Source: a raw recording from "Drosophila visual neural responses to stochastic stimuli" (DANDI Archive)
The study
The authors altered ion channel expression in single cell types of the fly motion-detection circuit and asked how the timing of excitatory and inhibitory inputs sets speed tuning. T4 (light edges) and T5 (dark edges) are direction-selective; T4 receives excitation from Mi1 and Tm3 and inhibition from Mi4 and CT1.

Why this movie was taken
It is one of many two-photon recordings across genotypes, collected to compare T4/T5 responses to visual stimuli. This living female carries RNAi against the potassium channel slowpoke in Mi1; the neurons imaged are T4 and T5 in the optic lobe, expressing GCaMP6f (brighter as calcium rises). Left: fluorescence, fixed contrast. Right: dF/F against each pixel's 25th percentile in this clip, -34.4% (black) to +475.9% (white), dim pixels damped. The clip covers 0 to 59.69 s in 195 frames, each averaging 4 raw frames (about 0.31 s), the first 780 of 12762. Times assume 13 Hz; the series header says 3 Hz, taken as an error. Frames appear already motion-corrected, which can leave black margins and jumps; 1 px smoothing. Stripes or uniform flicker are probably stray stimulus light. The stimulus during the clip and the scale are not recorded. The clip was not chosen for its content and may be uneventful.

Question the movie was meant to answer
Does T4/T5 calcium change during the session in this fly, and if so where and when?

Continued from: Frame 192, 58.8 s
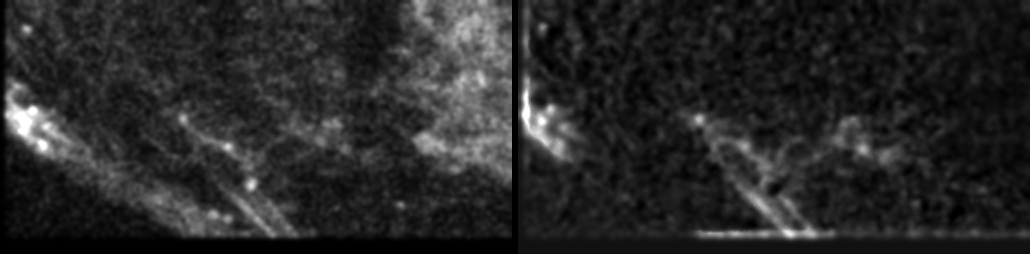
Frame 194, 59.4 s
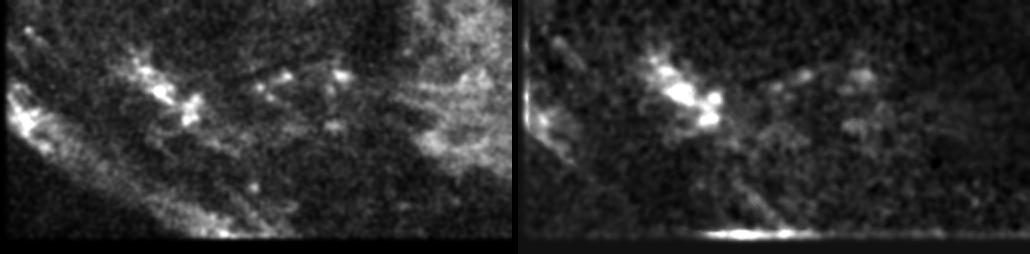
The fifth T4/T5 response sweeps up both rows of arbors, the direction of the first and second responses. At 59.1 s the upper strand jumps to the top of the dF/F scale as the fibres past the band's lower end begin to fade. By 59.4 s the lower strand has cleared and calcium extends toward the tuft. In the inner cluster, one strong spot at 59.1 s gives way to spots farther up. The strip between the rows, which carried the downward sweeps, stays mostly quiet. This handover in parallel fits a light edge crossing the retinotopic map, with axons serving the lower positions falling silent first.

Several strand spots stay saturated across both frames, so neighbouring arbors overlap in time. The patch at the band's upper end barely changes and then dims. The image margin contributes a bright line beside it, but the separate spots within it appear only with rising light, so dendritic calcium remains the better reading. The rise at the band's lower edge follows the margin and is not secure.

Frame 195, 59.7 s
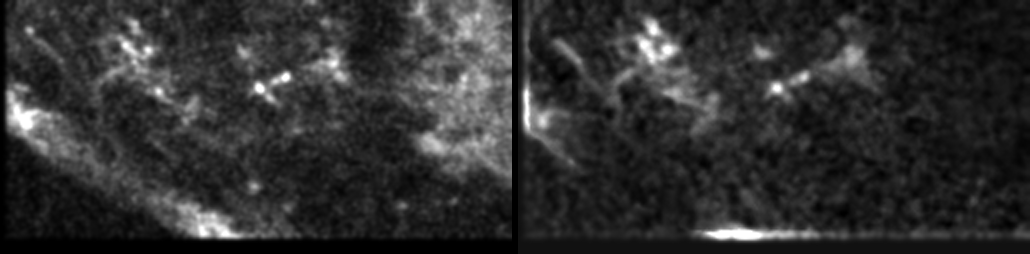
The fifth T4/T5 response moves on up the retinotopic map, with the outer row's calcium passing from the upper strand to the tuft. Within one step the saturated strand spots fall to a faint outline, while several separate tuft spots reach the top of the dF/F scale; at 59.4 s the tuft was only beginning to respond. The inner cluster's lowest spot also clears, two beads higher up sharpen, and a new spot appears between them and the tuft, much as in the first sweep. The steady spot near the band's lower end stays in place, so arbors are probably being driven in turn.

The curved neurite fills with the tuft again, supporting it as those terminals' axon. The straight fibre near the band's upper end also brightens, though refocusing could contribute.

The clip ends mid-response. Five responses about 12 s apart, in both directions, suggest scheduled moving stimuli; without a control, Mi1 knockdown's effect on timing stays unknown.

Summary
T4 and T5 compute the direction of light and dark edges from timed excitation and inhibition, then send axons to direction-specific lobula plate layers. Their arbors here rest near baseline and respond in five discrete calcium events: about 9.8-13.5 s, 22.2-24.9 s (a weak rise from 20.3 s), 34.2-36.6 s, 46.5-48.9 s (a weak rise from 44.6 s), and from about 58 s to the clip's end. In each, calcium passes between arbors: upward in the first, second and fifth, downward in the third and fourth, at a similar pace. Uniform background light, probably stray stimulus light, rises with the first, third and fifth and falls with the second and fourth. Light edges, hence T4, probably drive the former and dark edges, hence T5, the latter. Other flies of the dataset show the same light steps at closely similar times, so the stimuli are scheduled. Arbors usually clear within a second or so. The strips of arbors are probably lobula plate terminals, the band a T4 dendritic layer, and the bright territory the cell-body rind, none confirmed by a label. Tissue shifts limit readings at the margins.

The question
Calcium clearly changes in this fly, so the movie answers the question for this clip, but only partly for the session: it covers 780 of 12762 raw frames. Upward sweeps lie in an outer row next to the band and an inner row next to the bright territory; downward sweeps lie mainly in the strip between, with overlap near the field's upper edge. The frames at 10.8-12.3 s, 22.8-24.3 s, 34.2-35.7 s, 46.5-48.0 s and 58.8-59.7 s show them best; 27-29 s shows rest. The patch at the band's upper end rises only with the light edges, but the bright line along the margin beside it is movement. Polarity separates T4 from T5 only by inference. The one control fly checked follows the same schedule, but it moves and its field differs, so the effect of slowpoke knockdown in Mi1 on timing stays unknown.

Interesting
1. Sweep direction selects the strip: outer and inner rows for upward, the middle strip for downward, under both rising and falling light. Two other Mi1 slowpoke flies and the control also show strips that alternate between these stimuli. This fits lobula plate layers with opposite preferences, known to hold T4 and T5 together (PMC5582866), perhaps for an oblique edge. I am fairly sure of the strips, less of which layer each is. Test: edges in four directions with layer-specific drivers.

2. Fibres past the band's lower end and the patch within the band fill mainly with rising light, whereas a process beside the band's upper end, with fibres leading from it, fills most strongly with falling light. These may be separate T4 and T5 axon routes. Confidence is moderate, with five events. Test: T4-only and T5-only drivers.

3. At 30.8-31.4 s the process by the band's upper end, a fibre and a swelling roughly double or nearly so, while the background light is level. It may be spontaneous T5 activity, an unseen stimulus detail or slight refocusing. Confidence in calcium is moderate, its cause unknown. Test: longer recordings in darkness, with controls.

